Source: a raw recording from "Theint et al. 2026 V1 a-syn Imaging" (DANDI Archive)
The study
Lewy body dementias involve alpha-synuclein aggregates in cortical neurons and impaired visual perception. Thy1-jRGECO1a mice received alpha-synuclein pre-formed fibrils, which seed aggregates, or a control solution in primary visual cortex (V1), and were imaged awake through a cranial window over the following months.

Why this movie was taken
It is one of many recordings collected to compare spontaneous and visually evoked activity. Mouse 432, awake and head-fixed, 5 months after injection, V1 at 73 µm depth; the file does not give its injection group. Two-photon imaging of jRGECO1a, a red calcium indicator that brightens when neurons and their processes fire; aggregates are not reported. Left: fluorescence. Right: dF/F against each pixel's 30th percentile, black 0% to white +79%; faint flickering grain is photon noise. By protocol, gratings in one of 8 directions were shown to the opposite eye for 1 s, with 3 s gray between; onsets and directions are not in the file. The clip is an excerpt (raw frames 434-1033 of 1500, 10 Hz), 4 averaged per frame: 150 frames, 0.4 s apart, 0-59.6 s. Pixels 1.1 µm. Rigidly aligned and smoothed; depth motion remains and bleaching is uncorrected. The picture may be rotated or mirrored.

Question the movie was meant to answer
Which cells or processes, if any, change in fluorescence during grating viewing, when, and is there any regular timing?

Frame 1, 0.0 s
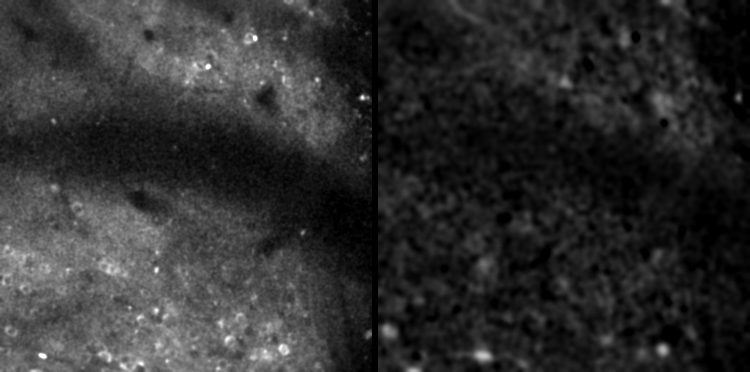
This is the superficial primary visual cortex of an awake mouse, 73 µm down, probably around the border of layers 1 and 2. Neurons express jRGECO1a, so calcium entering through voltage-gated channels during spiking brightens them. Ring-shaped cell bodies, whose nuclei largely exclude the indicator, lie on both banks of tissue and are most numerous on the lower one; between them lies neuropil, a diffuse mesh of dendrites and axons too fine to resolve. The broad unlabelled band is probably a large pial vessel or its shadow, and the small dark gaps are probably vessels or unlabelled cells. Compact bright spots may be processes seen end-on or indicator accumulations, so resting brightness alone does not mean firing.

In mouse V1, many neurons prefer particular grating directions, so each 1 s stimulus should recruit a subset, and a stimulus-locked response should recur on the roughly 4 s cycle or multiples of it. Alpha-synuclein seeding might alter that recruitment, but this mouse's group is unknown.

A few soma-sized spots along the lower edge stand clearly above baseline, so strong activity is sparse. Neuropil on both banks is also modestly raised, about 8–13% above its baseline, and the vessel band's haze is raised as much. A shift that general need not be firing; unbleached indicator or a different focus would do the same. One frame cannot show whether these signals are rising or decaying, or whether a grating is on.

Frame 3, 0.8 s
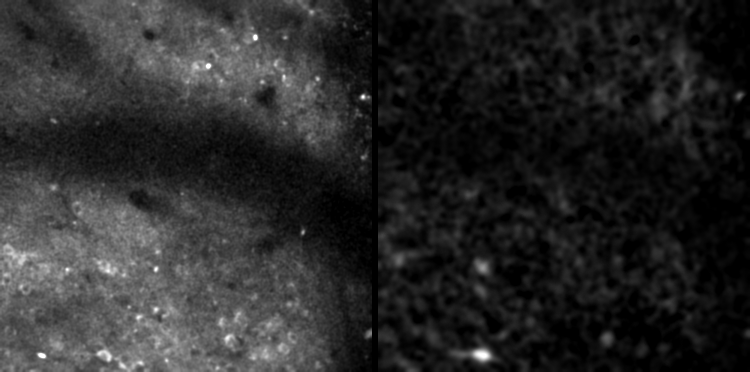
Activity is becoming sparser along the lower edge, where most of the cells that stood above baseline return toward it while one neuron stays active. The soma near the lower right edge still signals at 0.4 s and is almost gone by 0.8 s. Neuropil on both banks fades more gradually. Falls over several hundred milliseconds are plausible for jRGECO1a as calcium is pumped out and unbinds after a burst. The lower-edge neuron instead dips at 0.4 s and then exceeds its starting level, perhaps through renewed spiking, and a faint streak beside it may be one of its processes. A second neuron, in the middle of the lower bank, goes the other way and brightens steadily to 0.8 s, so it is probably starting its own bout of spiking.

Part of this could be depth motion, because several ring-shaped somata, including the fading one, also lose definition in the fluorescence image, as they would if they slipped out of focus. No broad recruitment of cells appears, so nothing here identifies a grating onset, and the interval is too short to judge timing.

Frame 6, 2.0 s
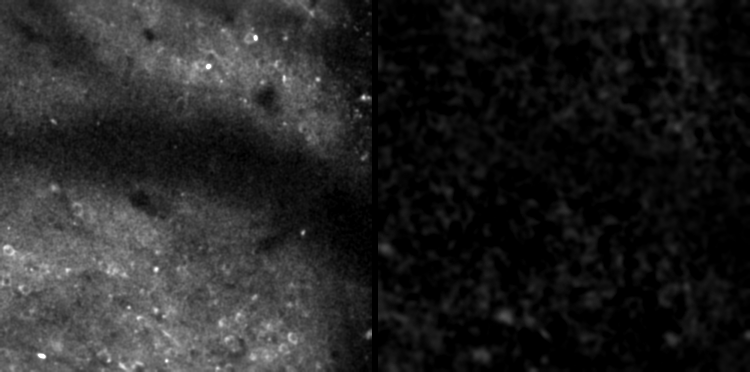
The imaged network settles into a quiet state by 2.0 s, with nearly all somata and neuropil close to baseline. The active neuron at the lower edge declines in steps over about 1.2 s, consistent with its spiking stopping and calcium being cleared.

At 1.2 s a handful of other soma-sized spots rise briefly, a few near the left edge and several at lower right. Most are gone by 1.6 s, while one at the left edge fades more slowly. A small spot and an oblique streak, probably a process, linger nearer the lower-edge neuron.

This could be a short, scattered burst, but tissue motion is a serious rival. The left-edge ring sharpens and the streak appears in the fluorescence image just as they signal, while the lower-edge soma loses its outline as it dims. Different cells may simply be moving through focus. With no sustained recruitment across the population, a grating response cannot be identified here.

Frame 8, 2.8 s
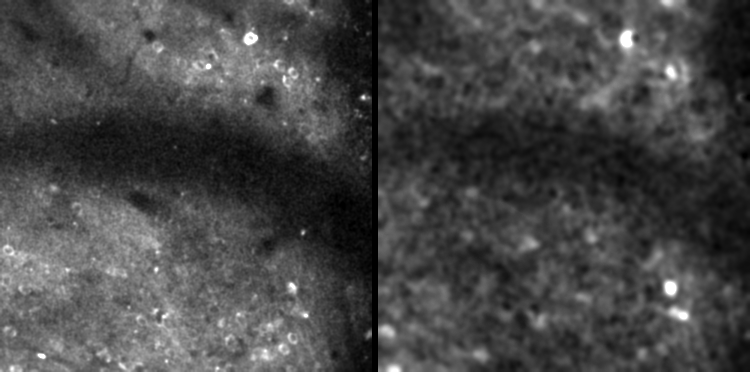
The network leaves its quiet state: neuropil on both banks of the vessel brightens by about 13% at 2.4 s and 22–25% at 2.8 s, while a few compact sources brighten much more. The neuropil rise suggests calcium entering many dendrites and axons at once, through shared visual input or an arousal change. The vessel band's haze brightens by the same fraction, as out-of-focus light from that tissue would. Bright neuropil gains almost three times as much light as the vessel band, so a uniform light offset cannot be the main cause.

On the upper bank, one ring-shaped neuron begins brightening at 2.4 s and is intense by 2.8 s, with a second source nearby. Two others appear abruptly at lower right, probably a soma and a smaller cell or process, and a ring-shaped neuron low on the left margin of the lower bank joins at 2.8 s.

Motion may still contribute: new rings sharpen on the upper bank while streaks at lower right vanish. The dark notch beside the brightest upper cell is not good evidence for displacement, since a persistently bright spot abuts it there. Running could cause both arousal and motion. This is the first plausible grating response, with onset between 2.0 and 2.4 s, but only recurrence near 4 s intervals would support that.

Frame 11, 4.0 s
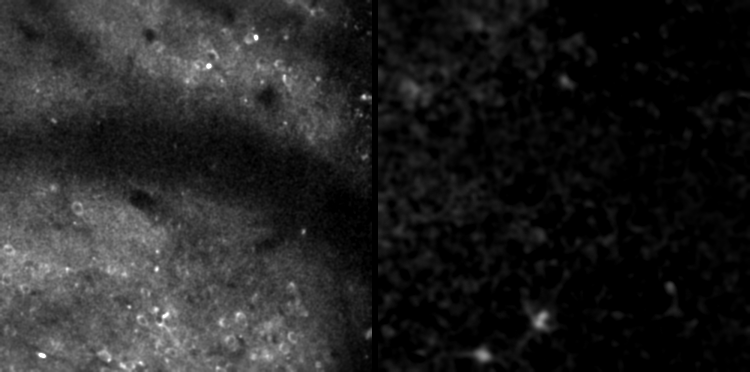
The shared activation ends: neuropil stays raised at 3.2 s, falls steeply by 3.6 s and is near baseline by 4.0 s. The whole episode lasts about 1.2 s, a plausible length for a response to a 1 s grating, but also for a brief bout of arousal or movement.

The individual neurons decay differently. The bright upper-bank ring fades from 3.2 s, whereas the lower-right soma holds until 3.2 s and then drops, leaving a faint trace by 4.0 s. This suggests that their spiking ended at different times.

One cell in the lower tissue outlasts the rest: already active with the neuropil, it stays bright and at 4.0 s stands out with short radiating branches, probably dendrites filled with calcium. A neighbour at the lower edge also signals, with a streak beside it.

The vessel band dims too and the right side darkens most, so depth motion or out-of-focus light probably shapes part of the neuropil's apparent rise and fall. A grating response remains unproven without recurrence, which a 4 s cycle would begin near 6.0–6.4 s.

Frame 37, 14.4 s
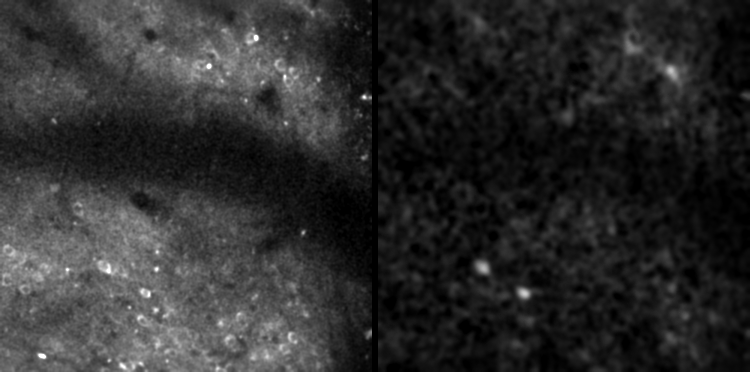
The cortex now shows shared activation recurring at times that fit the grating cycle. Neuropil on both banks peaks at 6.8 s and again at 10.8 s, each time about 13–16% above baseline, returns to baseline by 8.0 and 11.6 s, and is rising once more at 14.4 s. With the first peak at 2.8 s, the spacing is 4 s, which strengthens the visual-response reading. The vessel band's haze rises by at least the same fraction, so it cannot exclude some leaked screen light; the much larger absolute gain in bright neuropil shows that leak alone is not enough.

Individual neurons vary more. The ring-shaped neuron low on the left margin brightens with the neuropil at 6.8 and 10.8 s, as it did at 2.8 s, and is quiet between, so it is probably driven on each cycle. An upper-bank cell fires intensely at 10.8–11.2 s but shows only a faint rim at 14.4 s, perhaps because direction changed. Another begins brightening at 13.6 s, before the neuropil.

The neuron in the middle of the lower bank does the opposite: it is strongly active around 5.6, 8.0–9.6 and 12.4 s and much dimmer as the neuropil peaks at 10.8 s. Spontaneous firing, a delayed response to the grating's end or suppression by it could explain this.

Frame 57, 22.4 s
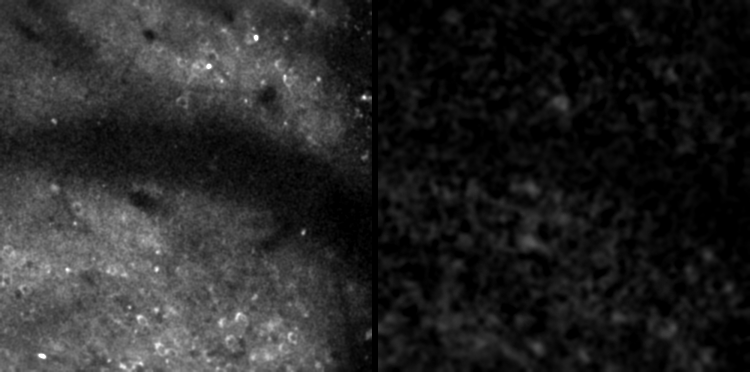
The cortex is activated together twice more, on schedule. Neuropil peaks on both banks at 14.8 s and 18.8 s, about 15–22% above baseline, and each time is back near baseline within about 0.8 s. All five peaks so far are 4 s apart, which supports grating-driven input.

Individual neurons keep different times within the cycle. The mid-lower-bank neuron is brightest around 16.4–17.2 s, between responses, with a neighbour flaring beside it at 16.8 s; it is still active at 18.4 s and fades as the neuropil peaks. The left-margin neuron again joins both peaks, while a lower-edge ring and an upper-bank cell stand out at 19.2 s. One lower-edge neuron, silent through the earlier cycles, joins for the first time at 18.8 s. Different tuning or spontaneous firing could explain this, and focus shifts may add to it.

At 17.6–18.0 s, and more deeply at 20.4–20.8 s, nearly the whole field, vessel included, falls 5–10% below baseline. Such uniformity argues against neuronal silencing alone; depth motion, a light change or blood-volume absorption are likelier, and gratings do lower the fluorescence of calcium-insensitive GFP in mouse V1 (PMC12119086). The weak neuropil rise at 22.0 s, fading by 22.4 s, may therefore be partly recovery. The response expected near 22.8 s is not yet evident.

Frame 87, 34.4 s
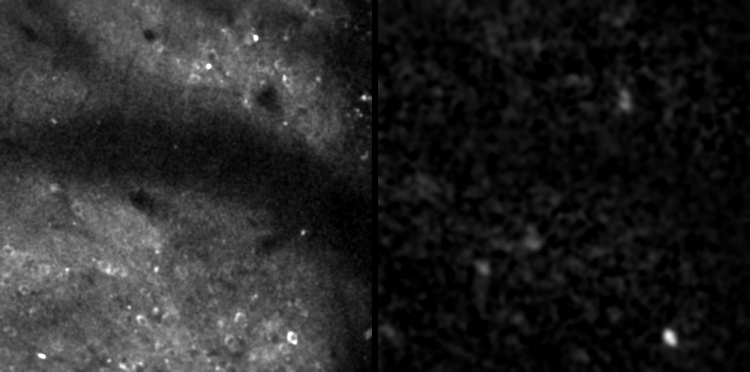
The cortex shows three more shared activations on the expected cycle. Neuropil peaks on both banks at 22.8, 26.8 and 30.8 s, about 11–16% above baseline, and is near baseline again within about a second each time. The regular spacing further supports grating-driven input.

Two lower-bank neurons follow it: the left-margin ring brightens at all three peaks, and the lower-edge neuron that first joined at 18.8 s does so too, most strongly at 30.8 s. During that last rise several other somata at the lower edge and lower right and one on the upper bank brighten; by 31.2 s the active set has partly changed.

Other neurons fire when the neuropil is quiet. One lower soma brightens abruptly at 32.4 s, stays intense through 33.6 s and fades by 34.4 s, suggesting sustained spiking, either spontaneous or after grating offset. The mid-lower-bank neuron again brightens between peaks, near 24.8, 29.2 and 32.8 s. A ring-shaped neuron at lower right is intense at 28.8–29.6 s and again at 34.0–34.4 s. Its outline was already visible at 22.4 s and its neighbours do not brighten likewise, so calcium entry explains it better than refocusing. Neuropil is barely raised at 34.4 s, so the next response is not yet clear.

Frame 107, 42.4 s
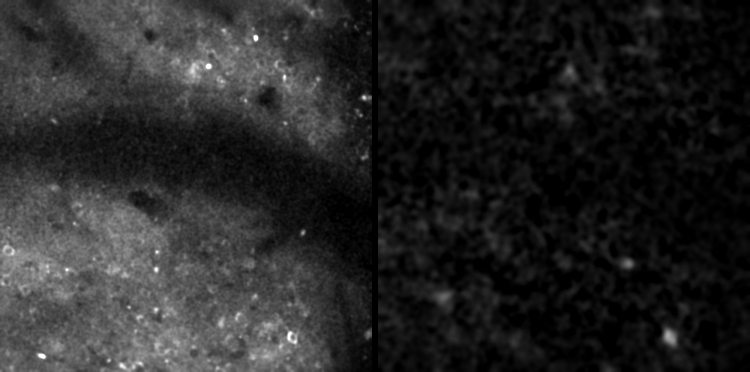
The cortex shows two more shared activations on the expected cycle. Neuropil peaks at 34.8 s, about 13% above baseline. The next response is weaker and has two humps, 6–8% at 38.8 and 39.6 s, and is over by 40.4 s, so the shared drive varies between cycles. A weak neuropil rise at 42.4 s could begin the next response, due near 42.8 s. The left-margin neuron and the lower-edge neuron that joined from 18.8 s brighten in both, the latter most at 38.8 s, so a weak neuropil response does not mean a weak response in every cell.

One lower-right soma is active from 36.8 s, before the neuropil, dims at 39.2 s and brightens again at 40.0 s, so it probably fires in more than one bout. A ring-shaped neuron beside the vessel's lower bank bursts twice, at 37.2 s and as the neuropil quiets at 40.0 s, each time fading within 0.8 s. Lower-edge neurons signal alongside the second burst, one with a diffuse halo at 40.4 s that may be dendrites. Offset responses, spontaneous firing and refocusing remain possible. The mid-lower-bank neuron brightens near 36.8 s and is silent from 38.8 s.

The whole field falls 4–6% below baseline around 35.6–36.4 s, after the first peak, but only 1–2% at 40.8 s, after the second. Blood-volume change could contribute, but so could motion.

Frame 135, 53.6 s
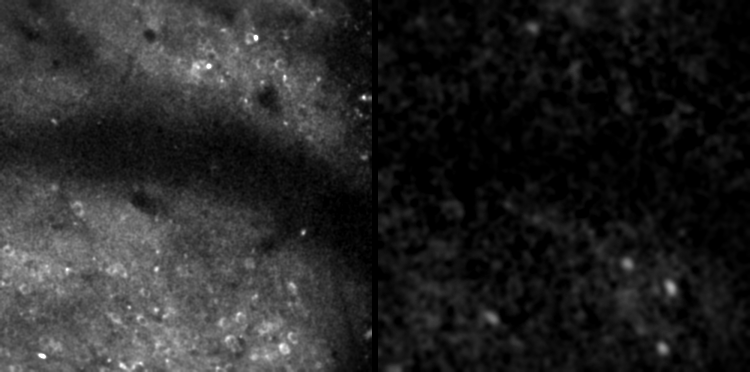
The cortex activates together three more times on the expected cycle. Neuropil peaks at 42.8 s, at 46.8–47.2 s and at 50.8–51.2 s. The rises are about 8–14% on the upper bank but only 5–9% on the lower, so the lower bank now responds less. The left-margin neuron still brightens each time. The abrupt whole-field fall by 51.6 s probably includes motion or another optical change.

Other neurons fire off the cycle. A lower-edge soma, inactive until now, flares at 48.0–48.4 s, just after a neuropil response, consistent with a brief burst. One lower-right soma brightens at 50.0 s, before the neuropil, signals again at 51.2 s and drops by 51.6 s. It returns at 53.2–53.6 s, about a second before the next response is due, so its firing is not strictly stimulus-locked. An upper-bank cell is active with the neuropil. Another, beside a persistently bright spot, flares at 52.0 s and is gone by 52.8 s. The mid-lower-bank neuron gives only a faint signal at 49.2 s.

By 53.6 s, other lower-bank somata signal within weakly raised local neuropil. This early, regional rise could be spontaneous, though many rings have sharpened, so refocusing may contribute. The field falls 6–10% below baseline at 52.4–52.8 s, over a second after the peak, and more mildly at 49.2–49.6 s; blood volume, motion or both remain possible.

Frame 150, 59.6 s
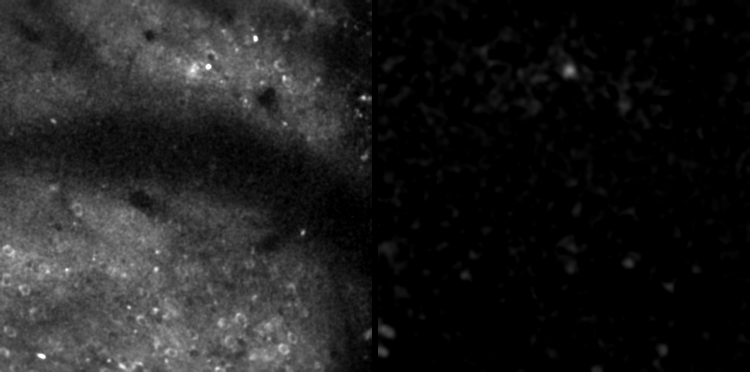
The cortex ends the clip with two more shared activations on schedule. Neuropil peaks at 54.8 s and 58.8 s, about 13–15% above baseline on the upper bank and 6–9% on the lower, and each fades over two frames, reaching baseline by 55.6 and 59.6 s. Grating-driven input remains the best explanation, since every 4 s cycle since 2.8 s has brought a rise. A focus shift may add to the last fall, as left-edge rings sharpen.

Some individual neurons again keep other times. One lower-right soma flares at 56.0 s in an otherwise dark field and is nearly gone by 56.8 s, consistent with a brief spontaneous or post-grating burst. A lower-bank soma already active at 53.6 s brightens again from 57.2 s, peaks around 58.0–58.8 s and fades by 59.6 s, so its spiking probably began before the shared response. An upper-bank cell fluctuates from 57.2 s onward.

The regular timing is not confined to the neuropil. The ring-shaped neuron on the left margin of the lower bank brightens again at 54.8 and 58.8 s, as it has in every cycle, while its ring keeps the same outline. It therefore probably responds to most grating directions, or to something else common to every trial.

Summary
In superficial V1, spiking opens voltage-gated calcium channels and jRGECO1a brightens, so diffuse neuropil signal pools many dendrites and axons while somata report individual neurons. The neuropil rises together on both banks of the vessel in all fifteen 4 s cycles, peaking within 0.8 s of 2.8, 6.8, 10.8 s and so on to 58.8 s. The first rise is largest, 22–25%; later ones are about 5–22%, last about a second, and shrink mainly on the lower bank.

Individual neurons differ. A ring-shaped neuron on the left margin of the lower bank brightens in every cycle. A lower-edge neuron is silent for four cycles, then joins most cycles from 18.8 s. Others burst at their own times, and one mid-lower-bank neuron fires mostly between neuropil peaks until about 38 s, then is almost silent.

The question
The movie answers most of it. Neuropil and several somata change about every 4 s, matching 1 s gratings plus 3 s gray. Grating-driven input is the best explanation; in other mouse V1 recordings neuropil responses to gratings are also more reliable than those of nearby cells (PMC5519560). The vessel band brightens by a similar fraction, so it does not exclude leaked screen light, but bright neuropil gains about twice as much light, and single cells are selectively active. Stimulus-locked arousal or movement remains possible, since onsets are not recorded. Persistently bright spots change little through the cycle, so focus shifts explain little of the locked cell signals.

Direction tuning cannot be tested without directions. Nothing here shows an effect of alpha-synuclein.

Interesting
First, the mid-lower-bank neuron peaks 1.6–2.8 s after the neuropil in each of nine cycles and is dimmest at or just after neuropil peaks. Gratings may suppress it, or it may respond late after grating offset. Confidence is moderate, from one cell. Stimulus-aligned averaging by direction, with running and pupil size, would test it.

Second, the same neuron nearly stops signalling after 38 s. Its ring dims while neighbouring bright spots and rings largely keep their contrast, so a change in its own firing is more likely than focus drift. Longer recording with a depth stack would decide.

Third, neuropil responses weaken on the lower bank, from about 10–26% in the first five cycles to 4–9% in the last five, while the upper bank shows no clear decline after the first response. Resting fluorescence falls only early and is then steady, so bleaching is an unlikely cause. Local adaptation, a slow tissue shift or the sequence of directions remain possible; confidence in a biological cause is low. Comparing responses to the same direction across the full recording would separate these.

